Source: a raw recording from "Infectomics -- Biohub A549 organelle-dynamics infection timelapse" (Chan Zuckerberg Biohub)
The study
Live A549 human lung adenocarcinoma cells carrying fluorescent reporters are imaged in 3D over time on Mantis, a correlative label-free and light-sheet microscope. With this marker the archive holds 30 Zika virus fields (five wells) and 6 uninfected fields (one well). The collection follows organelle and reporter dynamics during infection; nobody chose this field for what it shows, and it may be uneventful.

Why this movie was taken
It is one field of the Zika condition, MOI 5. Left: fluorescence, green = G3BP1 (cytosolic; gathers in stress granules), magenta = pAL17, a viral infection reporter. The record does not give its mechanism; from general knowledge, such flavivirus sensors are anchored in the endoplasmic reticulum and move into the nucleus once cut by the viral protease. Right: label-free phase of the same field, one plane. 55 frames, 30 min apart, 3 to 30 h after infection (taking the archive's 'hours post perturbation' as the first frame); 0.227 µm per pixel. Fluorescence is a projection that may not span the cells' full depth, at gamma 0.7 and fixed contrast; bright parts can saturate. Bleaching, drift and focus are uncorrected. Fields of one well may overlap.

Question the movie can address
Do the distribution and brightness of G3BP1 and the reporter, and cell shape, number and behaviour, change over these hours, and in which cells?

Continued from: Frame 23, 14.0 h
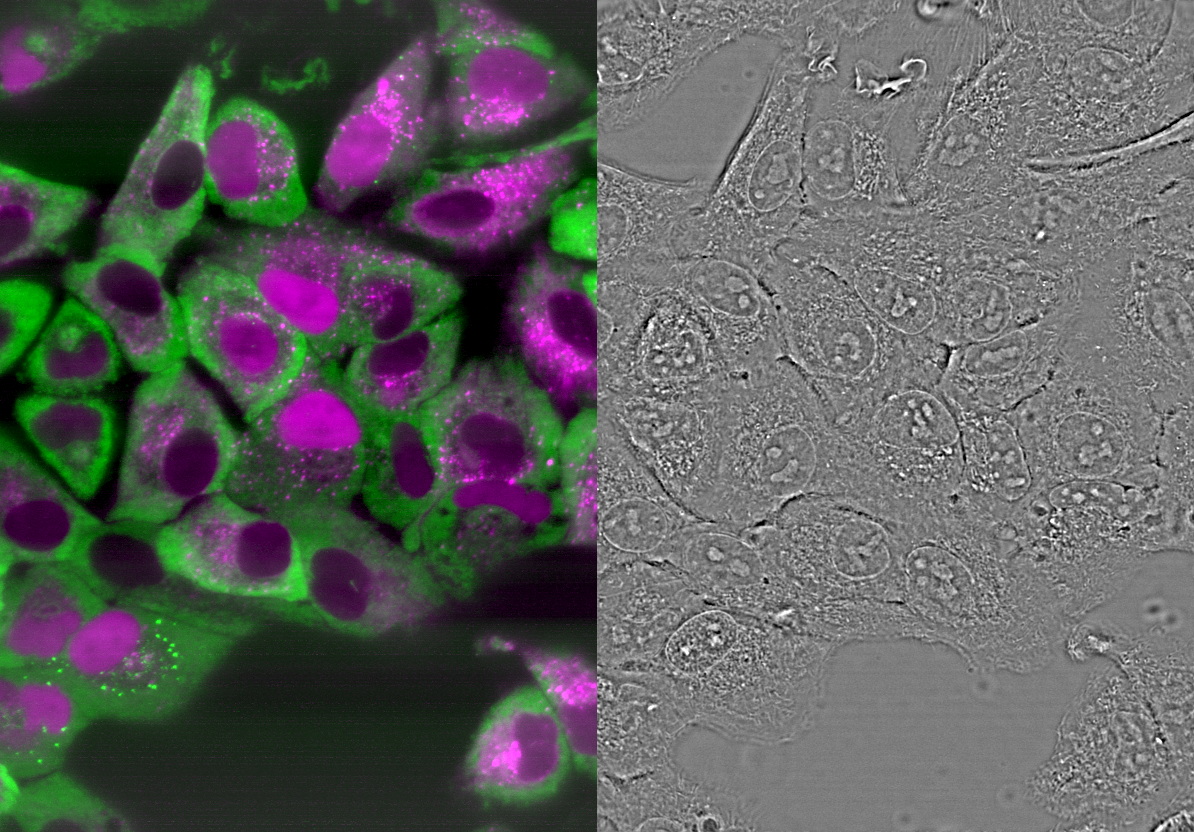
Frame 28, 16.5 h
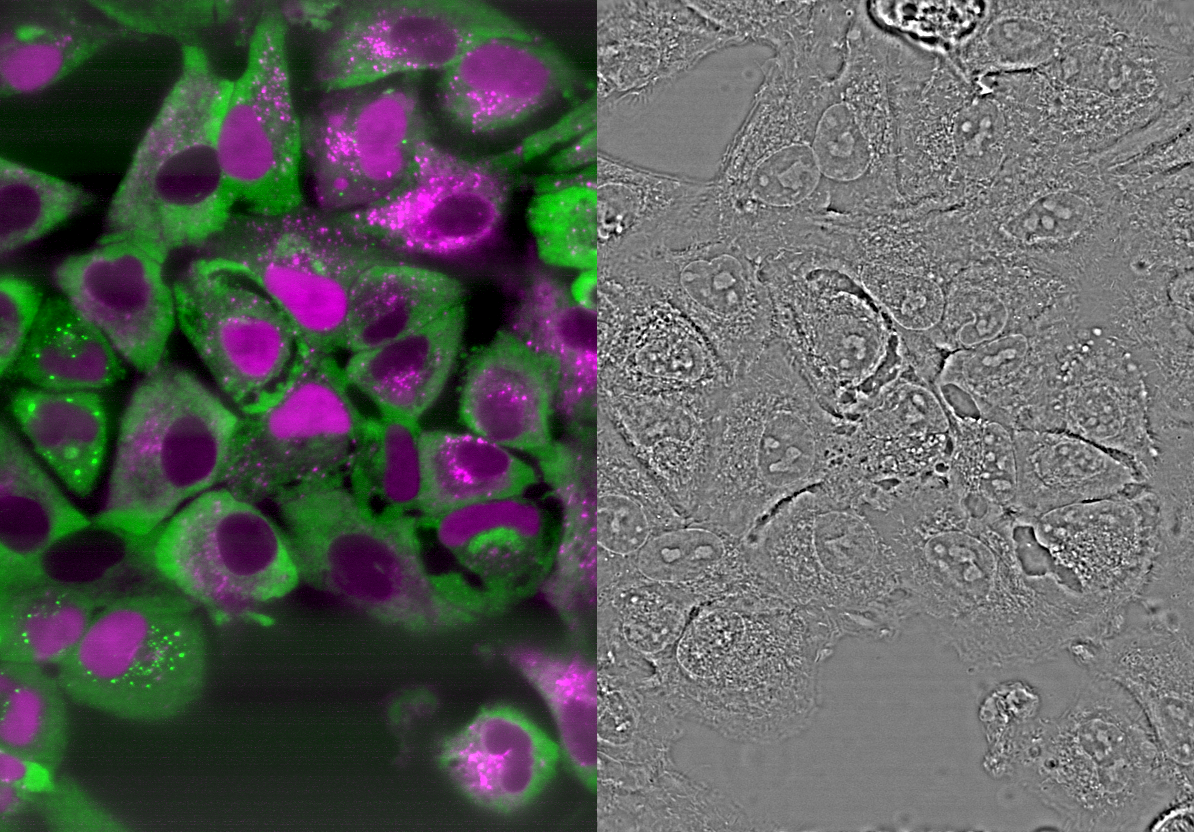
The stress-granule response spreads but stays cell-specific and dynamic. In the two small G3BP1-rich neighbours at the left, granules appear from 15.0 h in the upper cell and 15.5 h in the lower. In the lower cell they swell into large, bright bodies by 16.0 h and then shrink by 16.5 h; the upper cell's granules persist and draw in beside its nucleus. Assembly and loss within an hour fits reversible condensates. The lower-left edge cell keeps its granules throughout. The pAL17-rich daughter near the top and the upper central cell show fine, fleeting G3BP1 dots around 15.5 h. Block of translation initiation by PKR remains a guess.

The G3BP1-rich cell beside the central pair gains nuclear pAL17, then voids open along its border from 16.0 h. Similar voids grow from 14.5 h around another cell, whose nucleus bends into a crescent around a G3BP1-bearing patch. Lost cell-cell contact or swollen vacuoles could explain the voids; Zika causes vacuolation in other cells [PMC9555206].

Division continues: a cell at the right, still flat at 15.5 h, is furrowed at 16.0 h and two cells at 16.5 h. The vacated top site keeps a coarse, rounded body that never respreads, favouring death over mitosis.

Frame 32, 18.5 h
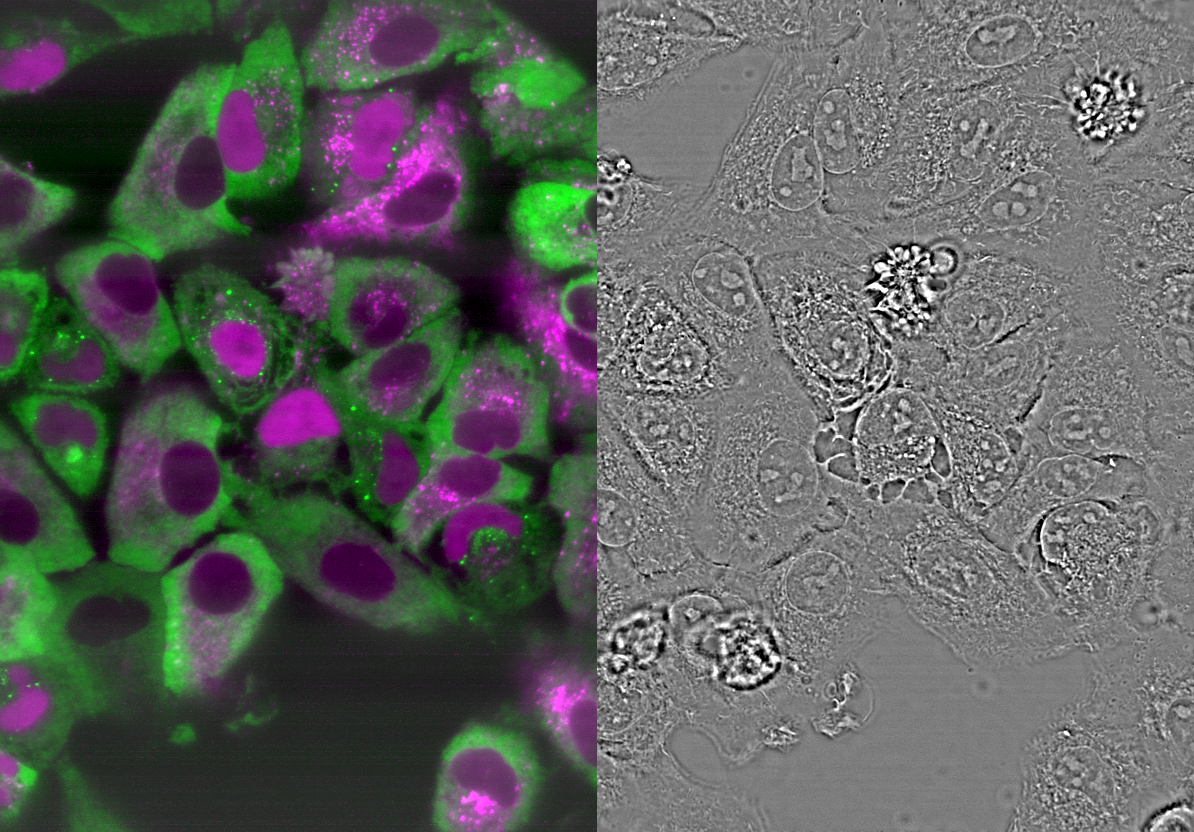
Death now overtakes division, and it strikes cells that already held nuclear pAL17. The granule-bearing lower-left edge cell collapses into a blebbing body by 17.0 h and an adjoining cell follows by 17.5 h, as does one at the upper right. The upper cell of the central pair is still spread at 17.5 h. By 18.0 h it has shrunk, with its reporter-filled nucleus in two bright pieces, and by 18.5 h it is a dim, spiky remnant. Blebbing and nuclear fragmentation fit apoptosis; the dimming could mean reporter escaping a failing nucleus or the remnant rising out of the imaged depth.

Dark-nucleus neighbours stay spread, strengthening the link between nuclear reporter and infection, though some cells with nuclear pAL17 survive. The elongated central cell rounds up on tethers, widening its surrounding voids, so lost contact explains these better than vacuoles; those around the crescent-nucleus cell largely close.

Stress granules appear at 17.0 h in the cell beside the central pair, then in a narrow neighbour and the crescent-nucleus cell, while the lower small left-hand cell loses its own by 18.5 h. The upper central cell died with only fine G3BP1 specks beside its nucleus, so large granules are not an obligatory prelude.

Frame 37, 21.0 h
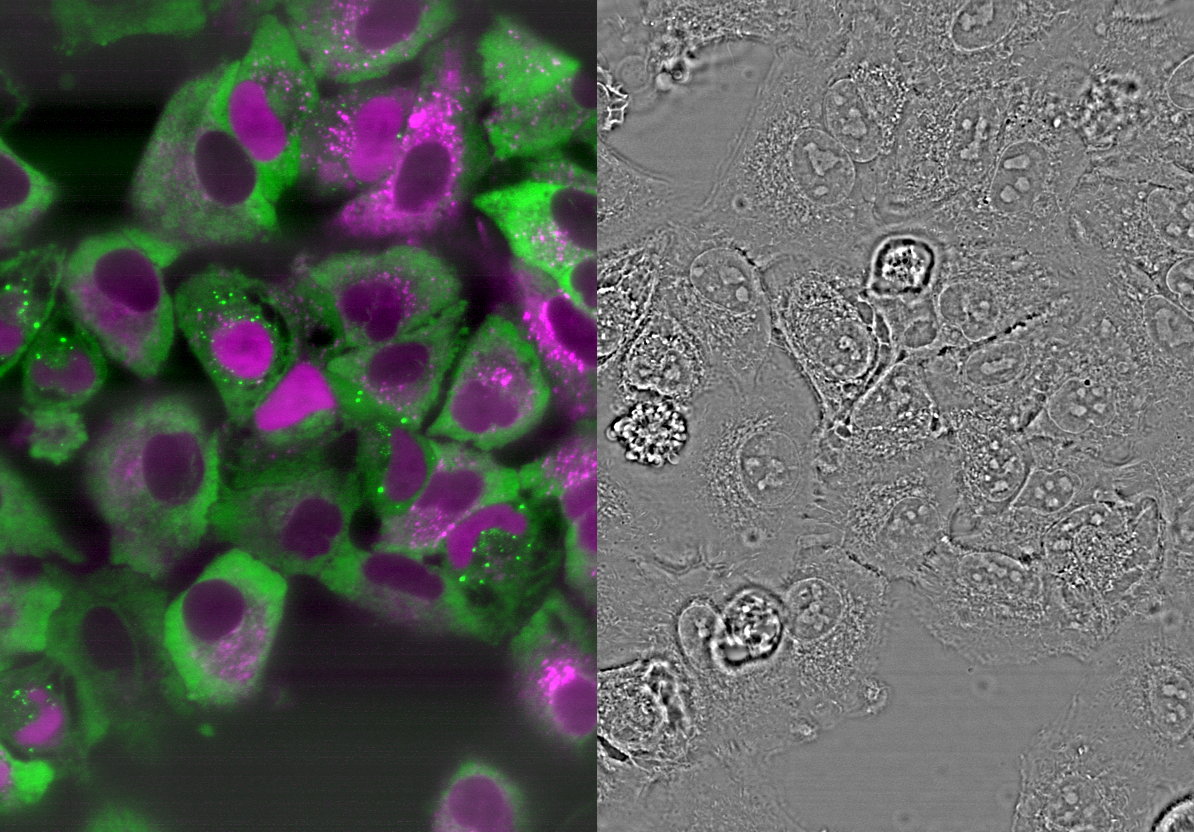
Infection-linked death and ordinary division now run side by side. In the lower centre, a spread, dark-nucleus cell loses its nuclear boundary at 19.0 h, becomes two cells by 19.5 h, and its daughters flatten with enlarging nuclei that remain reporter-poor.

Two cells with nuclear pAL17 die. The one at the upper left is spread at 19.0 h and blebbed into reporter-filled bodies by 19.5 h, which fits apoptosis. The lower of the two small neighbours at the left collapses by 20.5 h; its granules had already dispersed, so it did not die at the height of that response. The upper central cell's corpse fades from fluorescence while its body persists in phase, so it may have lost its contents or lifted out of the imaged depth; fading alone does not show membrane failure.

The elongated central cell, with the strongest nuclear reporter, survives: its tethers shorten and surrounding gaps narrow, so its contraction was not terminal. G3BP1 granules multiply in the cell beside it and persist around the crescent nucleus. These cells have tolerated granules for hours, so granule formation does not mean imminent death.

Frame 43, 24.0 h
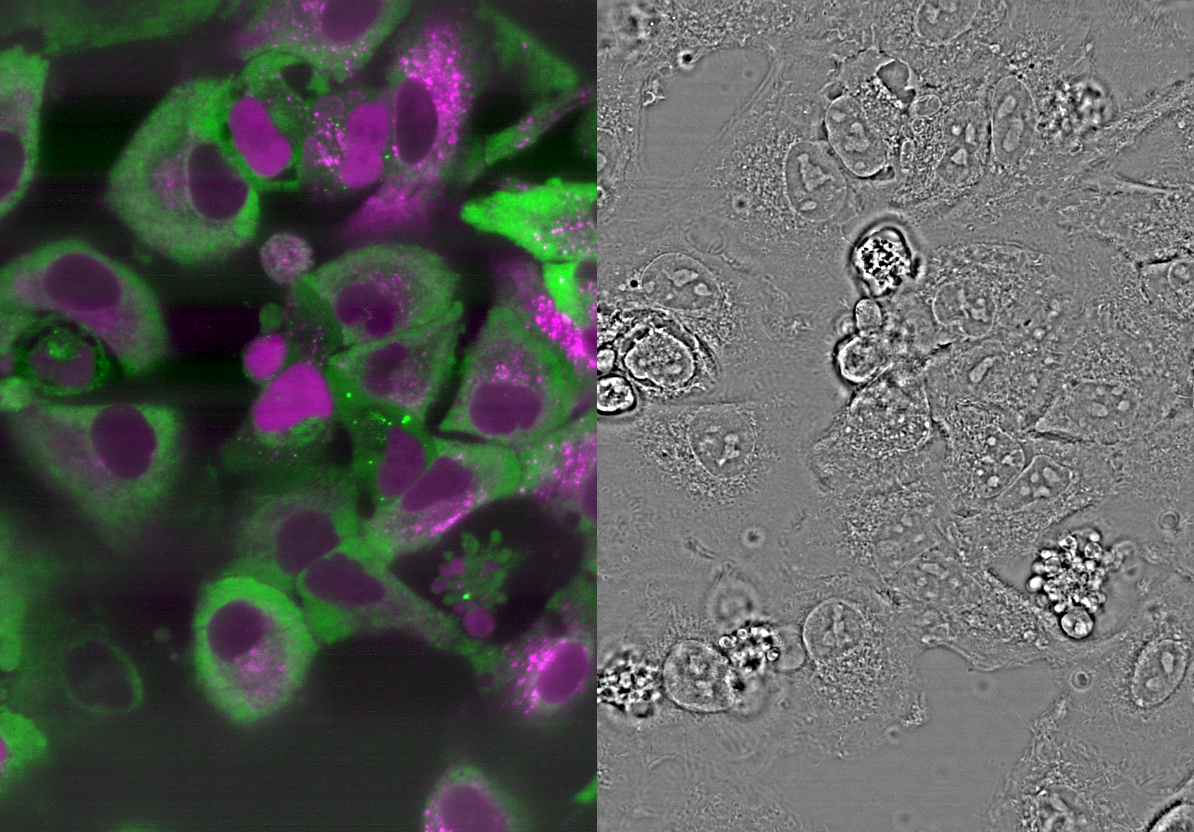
Vacuolation and collapse now catch up with cells that had tolerated granules for hours. In the cell beside the central pair, G3BP1 granules thin out from about 22.5 h as the cytoplasm becomes a lattice around dark voids. It is still spread at 23.5 h, but by 24.0 h only rounded, reporter-filled bodies remain. The crescent-nucleus cell collapses into a blebbed cluster in the same half hour, and the last granule-bearing cell at the lower left is blebbing by 22.5 h. Such abrupt ends fit apoptosis; the lattice could be endoplasmic reticulum-derived vacuoles, known from Zika in other cells.

Voids also open beside the reporter-filled nucleus of the G3BP1-rich upper cell by 24.0 h. The elongated central cell survives, and from about 23.5 h G3BP1 starts to collect in a small cap against its nucleus. Most dark-nucleus neighbours also survive, so death still favours nuclear-reporter cells.

The upper central corpse is fluorescent again from 22.0 h, so it kept reporter after all and its fading reflected imaging depth.

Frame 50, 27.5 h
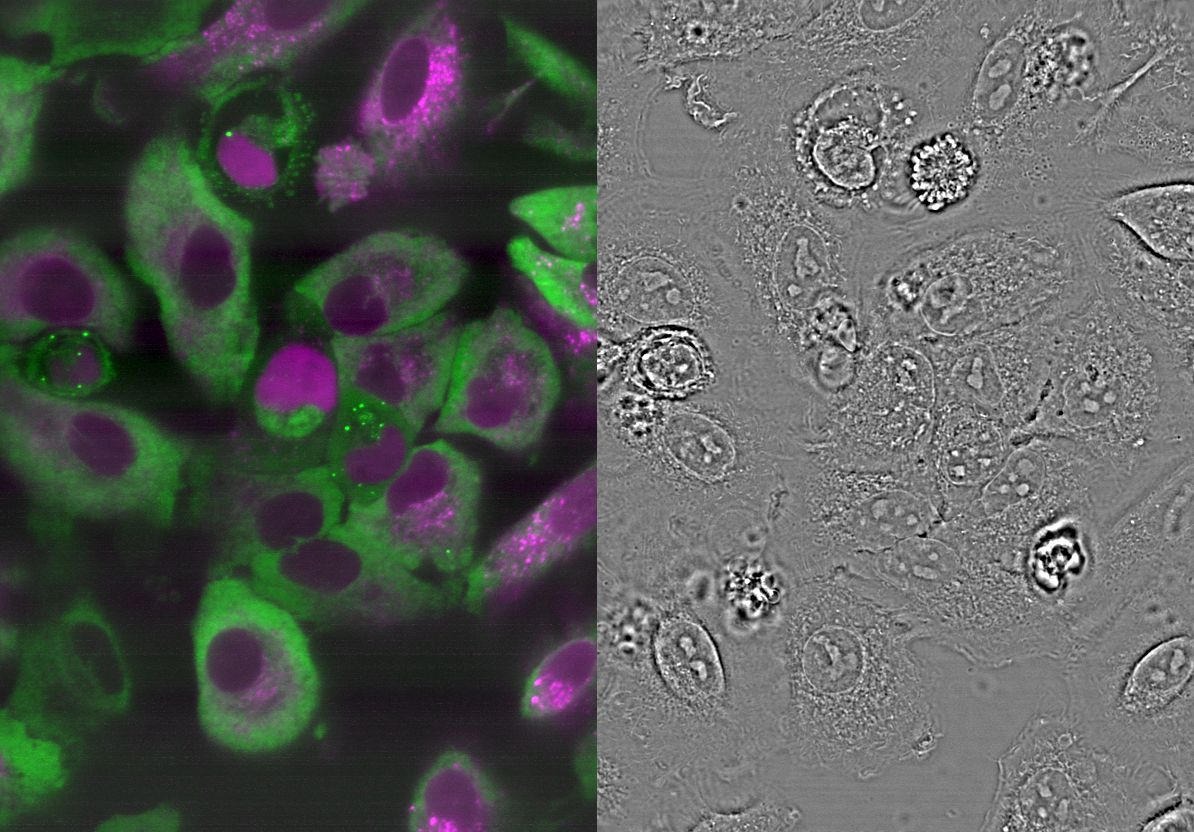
Two cells with reporter-filled nuclei now fail in different ways, side by side. In the G3BP1-rich upper cell, voids enlarge over hours while bright G3BP1 granules collect in the thinning cytoplasm. By 27.0 h its margin has beaded into droplets, while a thin G3BP1 rim still encloses an unfragmented nucleus that has shrunk by about a third in area since 24.5 h. This resembles the paraptosis-like vacuolation reported for Zika in neural progenitors [PMC9555206]. Its neighbour, the pAL17-rich daughter, is still spread at 26.5 h but is a blebbed body by 27.0 h, which fits apoptosis.

The elongated central cell survives, and its G3BP1 cap thickens until about 26.5 h, when it is roughly twice as bright as the cytoplasm beyond it. The cap may lie over membranes reorganised for replication, since G3BP1 can localise with Zika replication complexes [PMC6613768], or simply fill thicker cytoplasm. The narrow cell below it keeps its granules, and granules sharpen in the small vacuolated cell at the left.

Dark-nucleus cells remain healthy: one elongates toward the centre, reaching the site of an earlier corpse. Corpse material also shifts onto two such cells from 26.0 h; engulfment is possible, but it may simply lie on top.

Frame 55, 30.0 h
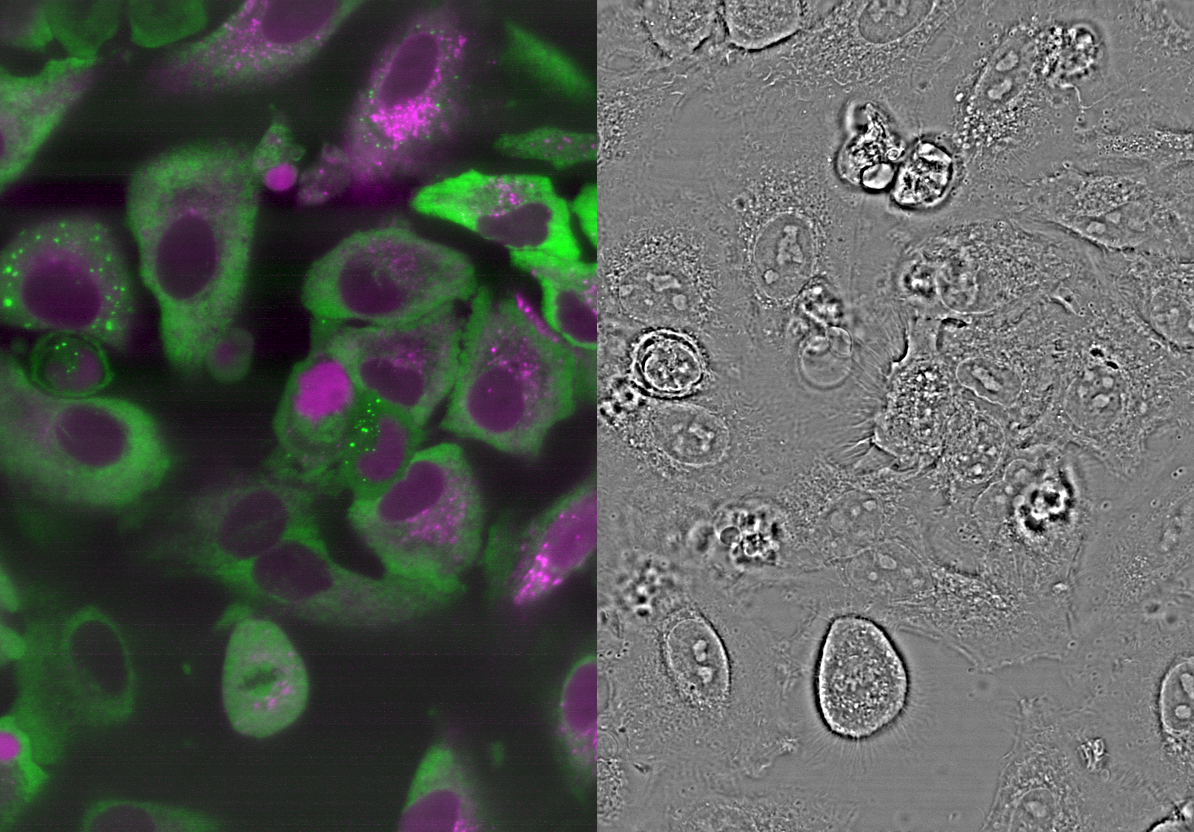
The last long-lived cell with strong nuclear pAL17 now appears to fail. The elongated central cell is stable through 29.5 h, but by 30.0 h its nucleus has lost about 40% of its area and brightened, as expected if the same reporter is packed into less space. Its G3BP1 cap has loosened and its margin has pulled back onto retraction fibres. This suggests early apoptosis, though it recovered from an earlier contraction and the movie ends here. The vacuolated upper cell keeps its nucleus until 28.0 h, then breaks into droplets by 28.5 h; a compact pAL17-filled sphere later sits among them, perhaps the condensed nucleus.

A left-hand cell forms bright G3BP1 granules between 29.5 and 30.0 h with no nuclear pAL17 rise, so translation arrest may precede detectable reporter release, or have another cause.

Division continues: a G3BP1-rich cell at the right edge is a sphere at 28.0 h and two cells by 28.5 h, a sphere at the top becomes two cells by 30.0 h, and the lower central cell reaches probable metaphase, with a central bar excluding G3BP1. Over 27 h, death has mostly struck nuclear-reporter cells, consistent with asynchronous infection, while reporter-poor cells kept cycling.

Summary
Zika exposure does not act uniformly on this A549 island. Many cells stay spread and cycling, while a scattered subset relocates pAL17, often condenses G3BP1, and often dies. Early on, from 3 to 7 h, G3BP1 is diffuse, pAL17 is mainly perinuclear and three cells divide. Two central cells give the first hint of nuclear pAL17 by 8.5 h, climbing in parallel, with a slower rise in a lower-left edge cell; others follow from 10.5 to 14 h, consistent with viral protease releasing the reporter at different times. From about 10.5 h G3BP1 also gathers beside some nuclei. G3BP1 granules, probably stress granules, appear from 12.5 h and spread to more cells, plausibly because translation initiation is blocked; some disperse within hours. Collapse becomes frequent after 16.5 h, mostly among nuclear-reporter cells. Some bleb or fragment, as in apoptosis; others first fill with voids, around 22.5–28.5 h. The elongated central cell keeps strong nuclear reporter for about 20 h, then shrinks at 30 h. Reporter-poor cells keep dividing, with another in probable metaphase at the end.

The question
The movie answers this partly. Distribution clearly changes in particular cells: pAL17 is brighter in some nuclei at 14 h than at 7 h beside neighbours that stay dark, and G3BP1 granules are visible at 14, 21 and 30 h. Reporter-filled nuclear area grows from about 3% to 12% of cell area by 13 h, then falls as those cells die. Compact G3BP1 granules go from at most 4 per frame sampled before 12.5 h to about 30 between 13.5 and 22.5 h. Two uninfected fields from the same experiment show no comparable rise in either, with 0–4 granules in every frame sampled, and a second Zika well shows both rises. This ties the changes to the Zika condition, but all control fields come from one well and no infection stain identifies which cells are infected. Blebbed bodies and voids show that shape changes too, mostly in nuclear-reporter cells. Total brightness is not measurable with uncorrected bleaching and focus. Divisions, deaths and cells crossing the field edge leave net number uncertain.

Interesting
First, granules, nuclear reporter and death are only loosely coupled. The central pair had strong nuclear pAL17 without large sustained granules, whereas other cells carried granules for hours, one lost its granules before dying, and one formed them by 30 h without a nuclear rise. Infected cells may differ in PKR or unfolded-protein signalling, both linked to Zika stress granules in earlier work cited by PMC6613768, or in viral suppression of granules. I am fairly confident of the pattern, not the cause; PKR knockout with double-stranded RNA and eIF2α-phosphate staining would test it.

Second, neighbouring cells die by blebbing or after vacuolation, perhaps apoptosis and a paraptosis-like route. Confidence is moderate; an endoplasmic reticulum marker, a caspase reporter and caspase inhibition would separate them.

Third, G3BP1 gathers against the nucleus in several affected cells: in the top cell and the small left-hand daughters by 12 h, inside the crescent nucleus by 16 h, and as a cap in the elongated central cell from about 23.5 h, brightest near 26.5 h. It may be recruited to perinuclear replication membranes, as reported for Zika [PMC6613768, PMC10754076], or simply fill thicker cytoplasm. Dented nuclei alone are not specific, since uninfected cells also have lobed nuclei around pAL17-rich clusters. Confidence is low to moderate; co-staining viral NS3 and double-stranded RNA, with an inert cytosolic protein as a thickness control, would tell.

